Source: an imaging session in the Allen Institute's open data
# A reward's trace lasts through the next trial in the motor cortex of a mouse that mostly fails

In this patch of motor cortex, the busiest recorded neuron produced about 15 calcium transients a minute while the mouse worked for water. As water came, the neuron fell silent, and it took about 15 seconds to recover halfway. The mouse had long finished drinking by then, and the next trial was well under way. Other cells did the opposite, waking as she drank.

The effect stands out because rewards were scarce. The mouse had to earn them by activating one chosen neuron, and she succeeded on only 22 of 85 trials. She had one good stretch of about five minutes and ended in unbroken failure. The session therefore shows a circuit that registers success strongly and for a long time, while the one cell that produces success never comes under lasting control.

## The circuit and the task

Layer 2/3 of primary motor cortex receives input from sensory cortex, frontal cortex and thalamus. Its excitatory cells connect to one another and to the deeper neurons that send commands out of the cortex. A brain-computer interface gives one of these cells a consequence of its own. In the published version of this task, mice raise the activity of that "conditioned neuron" within minutes, most neighbours change little, and success climbs by about 23 percentage points over 40 trials (Daie et al., 2026, bioRxiv preprint).

Here a five-month-old female expressed the calcium indicator GCaMP6s in excitatory neurons. Twenty-eight hand-picked cells, 125 micrometres deep, were followed through four minutes of rest and 21 minutes of task. Each trial began with a tone and the water spout withdrawn out of reach. Fluorescence in the conditioned neuron drove the spout closer, and about 11 steps within ten seconds brought it to the tongue. The spout also crept forward unearned, roughly once every three seconds. Creep and small fluctuations supplied about five steps in a typical failed trial, so even failures came with some feedback.

This session had an unusual addition. Blue light came on for about 2.4 seconds after every trial, rewarded or not, and the cells could not be seen during it or for about a second afterwards. The mouse had received two brain injections, but the records do not say of what. The light's purpose is therefore unknown, as is the extent of her earlier training.

Signals below are percentage rises over each cell's baseline fluorescence. "Active" means more than 70% above baseline. A transient or burst is a distinct peak of at least that size, and probably reflects several spikes.

## A reward changes which cells are active

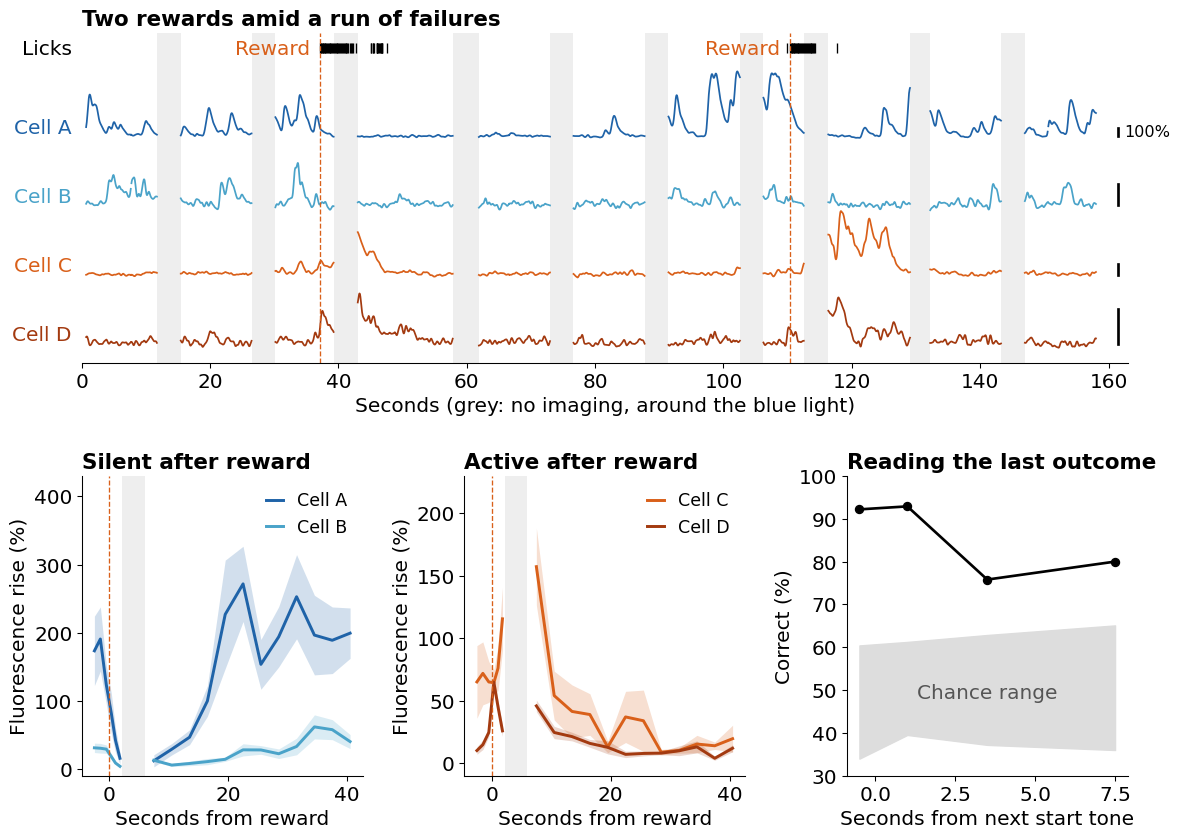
*Top: four cells around two late rewards. Bottom: averages over all 22 rewards, each followed until the next, with standard errors, and how well the population reveals the preceding outcome.*

The mouse drank in a bout of about 3.5 seconds, and the next trial began a median of eight seconds after the reward. In the last second before that trial, 12 of the 28 cells still differed according to whether the previous one had paid. Eight were higher after a reward and four were lower.

Cell A, the busiest neuron, was active in that second after 39 of 62 failures but after only 3 of 22 rewards. Its mean signal was 169% after failure and 19% after success. Its decline began about a second before the water, as the spout made its final approach, and it needed about 15 seconds to recover halfway (95% interval 14 to 18). Cell B needed about 25 seconds (20 to 34), longer than a whole trial and its pause.

Cell C went the other way, but more briefly. It was active before the next tone after 16 of 22 rewards and only 4 of 62 failures, with mean signals of 173% and 26%. It began to rise more than a second into drinking, and was higher after longer bouts. By the tone its signal was usually a fading tail: it fired afresh in the next trial after only three rewards, including the second one pictured. Cell D rose within the first second and was still slightly elevated late in the next trial. The aftermath of reward thus has several time courses, from a few seconds to half a minute.

Together the cells identified the previous outcome with 92% accuracy on held-out trials, weighting rewards and failures equally so that chance is 50%. Accuracy was still 80% in the second half of the next trial. After a whole failed trial had intervened, about 23 seconds after the water, it was 69%, only just beyond chance controls.

Slow indicator decay contributes to cell C's tail but cannot explain the rest, since transients fell by half within about a second and lingering fluorescence cannot make a cell silent. Nor can continued licking at the spout: accuracy was 93% on trials with no contact in the three seconds before the tone. After a reward the spout did stay at the mouth throughout the pause, but the difference outlived its withdrawal. A shared background glow would move cells in the same direction, whereas these moved in opposite ones. Brain position carried a little information about the outcome, 62% by itself, but the cells still gave 83% once motion and their common signal were discounted. The light followed both outcomes alike.

Outcome signals are known in this area. In mice performing a reaching task, layer 2/3 neurons report success and failure, and deeper neurons carry the result into the next trial (Levy et al., 2020, Neuron). Here the carry-over is plain in the upper layers themselves. The likeliest mechanism is a slow change in the animal's state, from waiting to consuming and back, delivered by long-range or neuromodulatory input. Posture, swallowing and licks that miss the withdrawn spout were not measured, so the cells may be following the body rather than storing a memory.

## That lasting signal brings no detectable advantage

A circuit that holds on to a reward might be expected to help repeat it. This one showed no sign of doing so from one trial to the next. The mouse succeeded on 6 of 22 trials that followed a reward (27%, with a wide 95% interval of 11 to 50%) and on 16 of 62 that followed a failure (26%). The same pre-trial activity that revealed the past outcome so well gave no useful forecast of the coming one.

The aftermath also required more than a burst in the conditioned neuron. After 14 trials in which that neuron burst but no water came, cell A's signal around the next tone averaged 138%, against 18% after rewarded trials. After near misses, when the spout had taken at least seven steps, it averaged 223%. The lasting switch therefore follows completed success, with its water and drinking. Whether it could guide slower learning over many trials is beyond what 22 rewards can show.

## The conditioned neuron peaks briefly and then fades

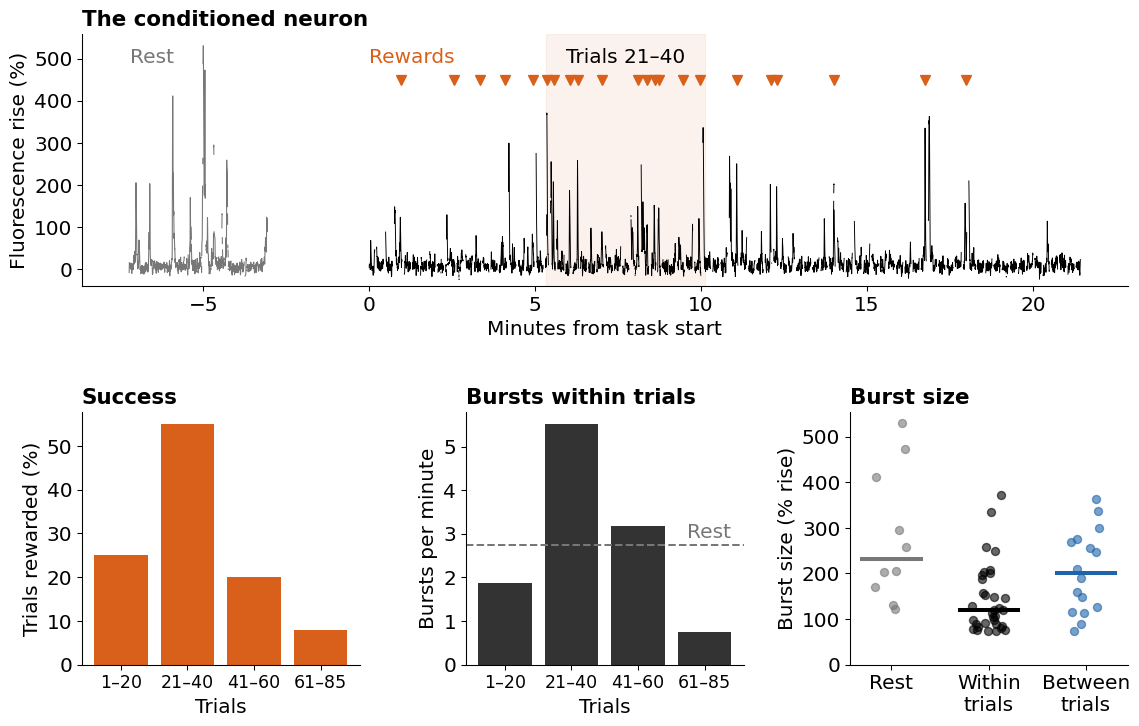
*The conditioned neuron at rest and through the task. In the bottom right panel each dot is a burst and the bars are medians.*

Success depended on single bursts. Every rewarded trial contained one, against 9 of 63 failures, and typically about two-thirds of the spout's steps came in the final second.

The neuron burst 1.9 times per minute of trial time in the first 20 trials, and 5.5 times per minute in the next 20. It then fell to 3.2, and to 0.8 in the last 25 trials. Success followed, at 25%, 55%, 20% and 8%. The final 13 trials all failed. Shuffling the order of trials produced so dense a run of rewards 3% of the time, and so dense a run of bursts 0.3% of the time. The decline is firmer than the rise, however: among the first 60 trials alone, those chances were 15% and 6%.

The experimenter eased the threshold by about a tenth during the first dozen trials, and the neuron's baseline dimmed by 13% over the session. Neither explains the arc. With threshold and brightness held constant, a simulated spout driven by the same activity earned 2, 10, 5 and 2 rewards in the four blocks, close to the real 5, 11, 4 and 2. The mouse still wanted water as the decline set in, for she collected her last two rewards within a quarter of a second and licked vigorously.

The good stretch need not have been learning. At rest, with nothing to gain, the neuron already burst 2.7 times a minute, and its bursts were larger: a median of 232%, against 120% within trials. That resting activity would have moved the simulated spout all the way in roughly 40% of ten-second periods. Resting on only ten bursts, this estimate cannot be told apart from the 26% the mouse achieved, but overall she did no better than idle activity would have. Perhaps the task put her in a state that did not suit this cell. Once bursts grew rare, so did the rewards that could reinforce them, and that loop may have completed the decline.

## Many of its largest bursts come when they are useless

Of the neuron's 49 bursts during the task, 16 came between trials, after the blue light, when they could not move the spout. They included six of the ten largest, and their median size was 200%. They even cost time, because the next trial waited for the neuron to go quiet. The usual 2.2-second gap after the light stretched to 4.3 seconds when such a burst occurred.

These bursts favoured the aftermath of success. The neuron was active just after the light on 10 of 22 rewarded trials and 5 of 63 failures, so the light alone rarely drove it. One reading is that the mouse repeated whatever had just worked, too early. Yet in a brief run before the task, with no logged rewards, imaging was blanked four times as it is for the light, and the neuron was strongly active after three of them. If the light was on then, it may have provoked the cell, or a movement, while it was still new.

A link to movement is plausible. The brain was slightly more displaced while this neuron was active, about 0.5 against 0.4 micrometres, which suggests a body movement and is far too little to fake the bursts. The neuron also kept the same closest partner throughout. Their correlation was 0.55 at rest and 0.42 in the task, and the partner was active around 53% of its bursts, against 25% by chance. The interface probably tapped one member of an existing group of cells with shared input, which went on firing for its own reasons.

## The task recruits four other cells

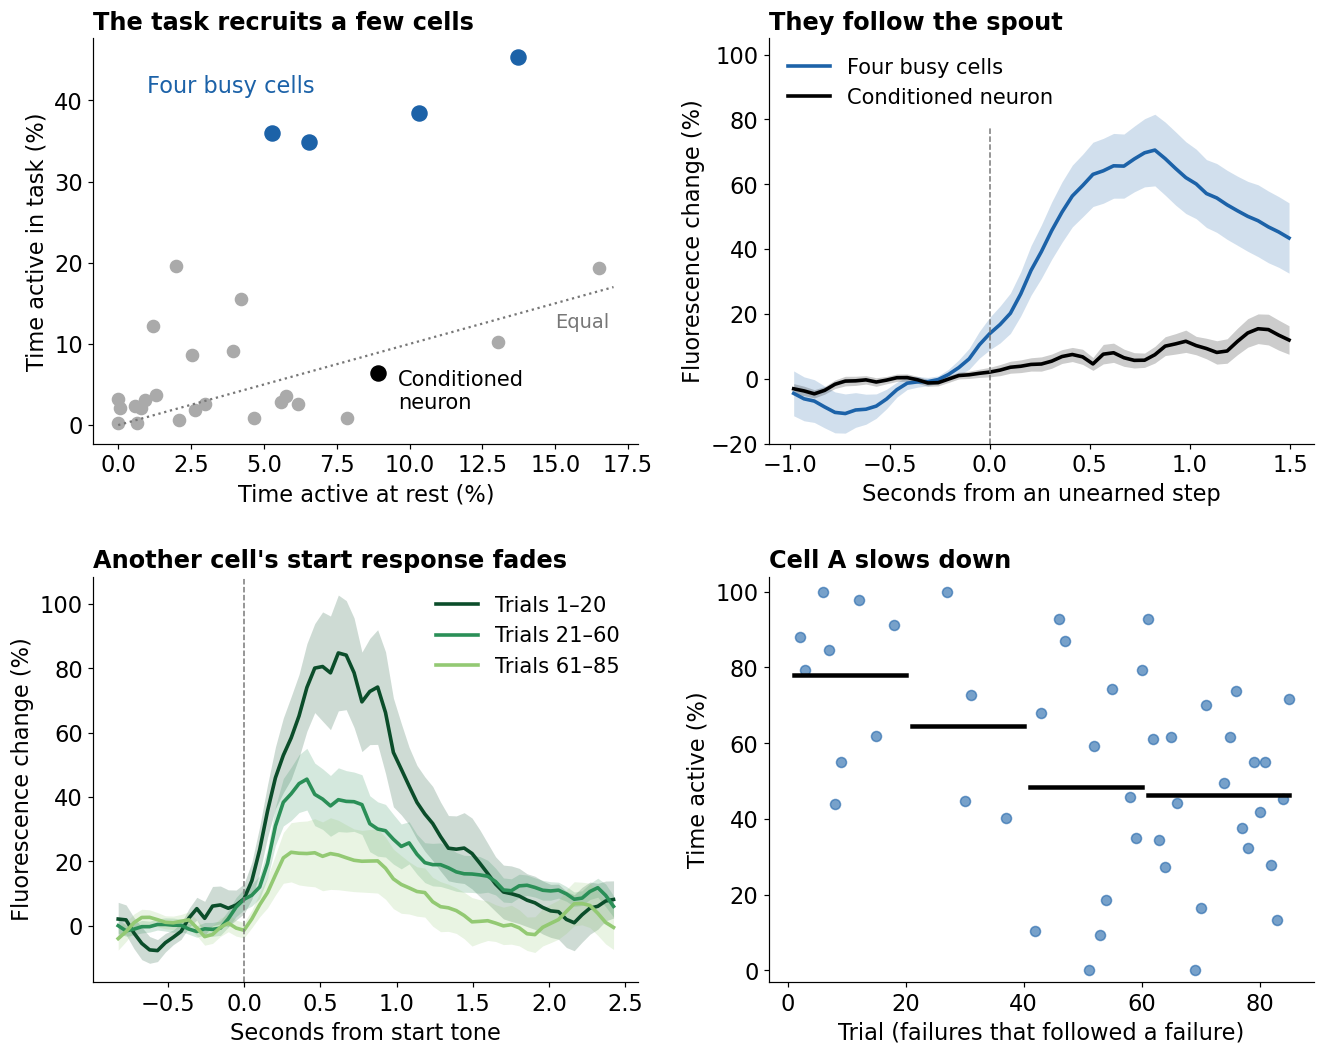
*Top left: each dot is a cell. Top right: responses to 88 spout steps that the conditioned neuron did not cause. Bottom left: one further cell's response to the start of trials that followed a failure. Bottom right: cell A across the session, with trials as dots and averages as bars.*

Most cells were sparsely active. The median cell was active 3% of the time, both at rest and in the task, where it produced 1.7 transients a minute. At a typical moment three of the 28 cells were active.

Four cells, including cell A, broke this pattern most clearly. They went from being active 5–14% of the time at rest to 35–45% in the task, and they produced 46% of all 1,713 transients. The conditioned neuron, the only cell whose activity paid, went from 9% to 6%, no reliable change. The task thus added activity very unevenly, and mostly to cells that earned nothing.

The spout's creep offers a natural test of what drives them, since it moves the spout without any burst in the conditioned neuron. Seven cells responded to isolated steps, including the busy four, whose signals rose by 30–75%. After unearned steps the four cells' average peaked near 70% at about 0.8 seconds. The conditioned neuron gained about 8%, against 3–5% at comparable quiet moments.

Feedback about the spout therefore reaches this layer, probably through sound or whisker touch and the small movements they provoke. It may not be purely sensory, because cell A began rising before the step, as if anticipating the regular creep. But it barely reaches the conditioned neuron. That may be by design, since the published task typically used cells with weak trial responses. Had each step strongly excited that cell, one step could have triggered the next and carried the spout home. The feedback instead went to cells with no hold on the spout, and three of the four busy cells were among those that reward turned down.

## Parts of the circuit wind down

The start of a trial combined the tone, the spout's withdrawal and usually a first step. About five cells answered with rises of a quarter or more. The conditioned neuron rose by less than 10%, a size seen in many cells and compatible with background fluorescence.

One responder weakened over the session. On trials following a failure, its average response in the first second fell from 62% in the first 20 trials to 17% in the last 25. Its transients stayed about the same size, which argues against bleaching. Habituation of an orienting reaction to the trial's start is a reasonable guess.

The four busy cells kept answering the spout, and in the last 25 trials they were still active 33–45% of the time. But rewards, which suppress them, had nearly stopped by then, and that hides a decline. In failures that followed a failure, cell A was active 78% of the time in the first 20 trials and 46% in the last 25. The brain also moved about 40% less in the final run of failures than in earlier ones, suggesting a stiller mouse. She may have been disengaging, as mice can late in the published task, which would deprive a movement-linked conditioned neuron of its drive.

## Three nearly silent cells share five large episodes

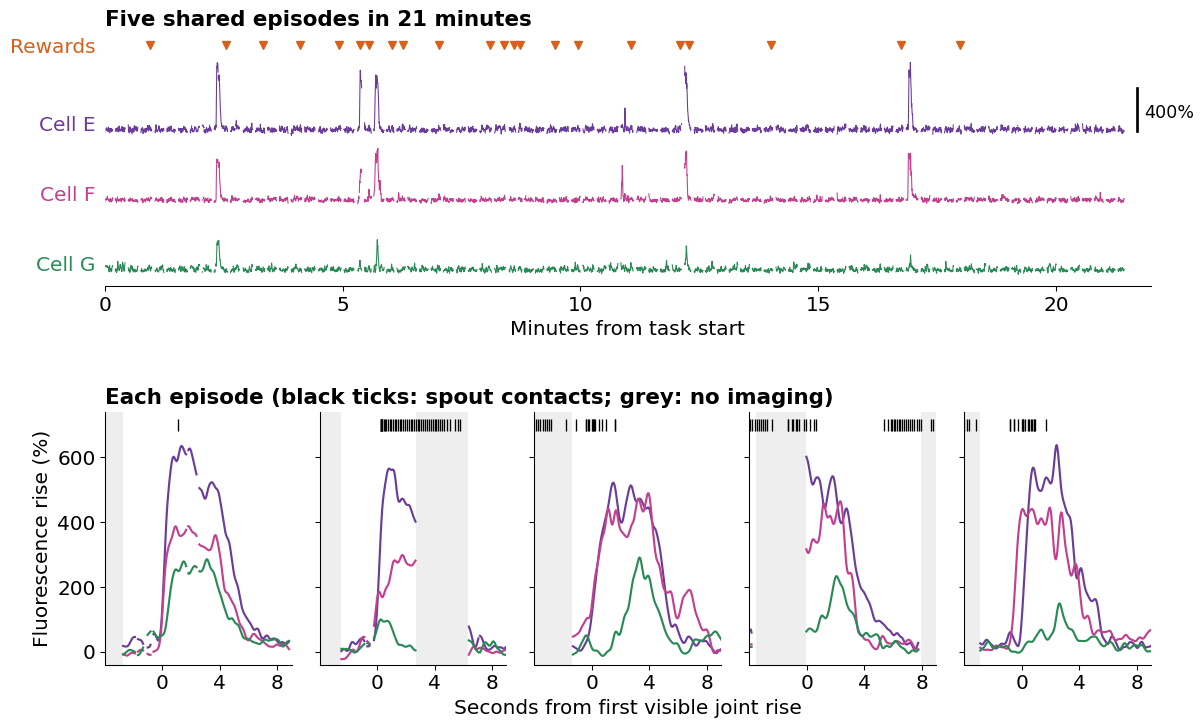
*Three cells across the whole task, with each shared episode enlarged below.*

The most unusual cells did almost nothing for minutes at a time. Then, on five occasions, cells E and F rose together to 520–640% and 300–490% above baseline and stayed high for three to five seconds. Cell G joined more weakly, often peaking later. The episodes filled 2% of the imaged time, and none occurred in the brief rest. E and F correlated at 0.89, yet they appear to be separate cells: their noise was independent, their time courses differed within episodes, and each had an event without the other.

Four of the five episodes began between one second before and ten seconds after a reward, a window chosen after the fact that covers 16% of the imaged time. Ordinary drinking did not recruit them, as the pair stayed quiet through the first two seconds of 21 of the 22 rewards. Three episodes instead coincided with ragged, irregular contacts on the spout, unlike the steady seven-per-second rhythm of drinking.

My guess is that these cells belong to a rare action such as wiping the face, with a paw brushing the spout. No video was available to check. Whatever the action, they show that a cell which looks silent in a short recording can be among the most strongly driven when its occasion arrives.

## What remains open

These are 28 selected cells in one mouse, so the fractions describe this sample and not the whole layer. The firmest result is that a reward rearranges their activity for longer than the pause between trials, with no sign of improving the next attempt.

The largest unknown is the blue light. Its duration was adjusted to fill a nearly constant sixth of the session, as one would do to keep a light-sensitive molecule switched on. A similar schedule has been used to block CaMKII, an enzyme needed for synaptic strengthening, in visual cortex (Widmer et al., 2022, eLife). A block of plasticity would fit the absence of a lasting gain. That is only a guess. Nothing recorded identifies such a molecule here, no trials were run without light, and a poorly suited neuron, scarce rewards and waning engagement could produce the same course unaided.

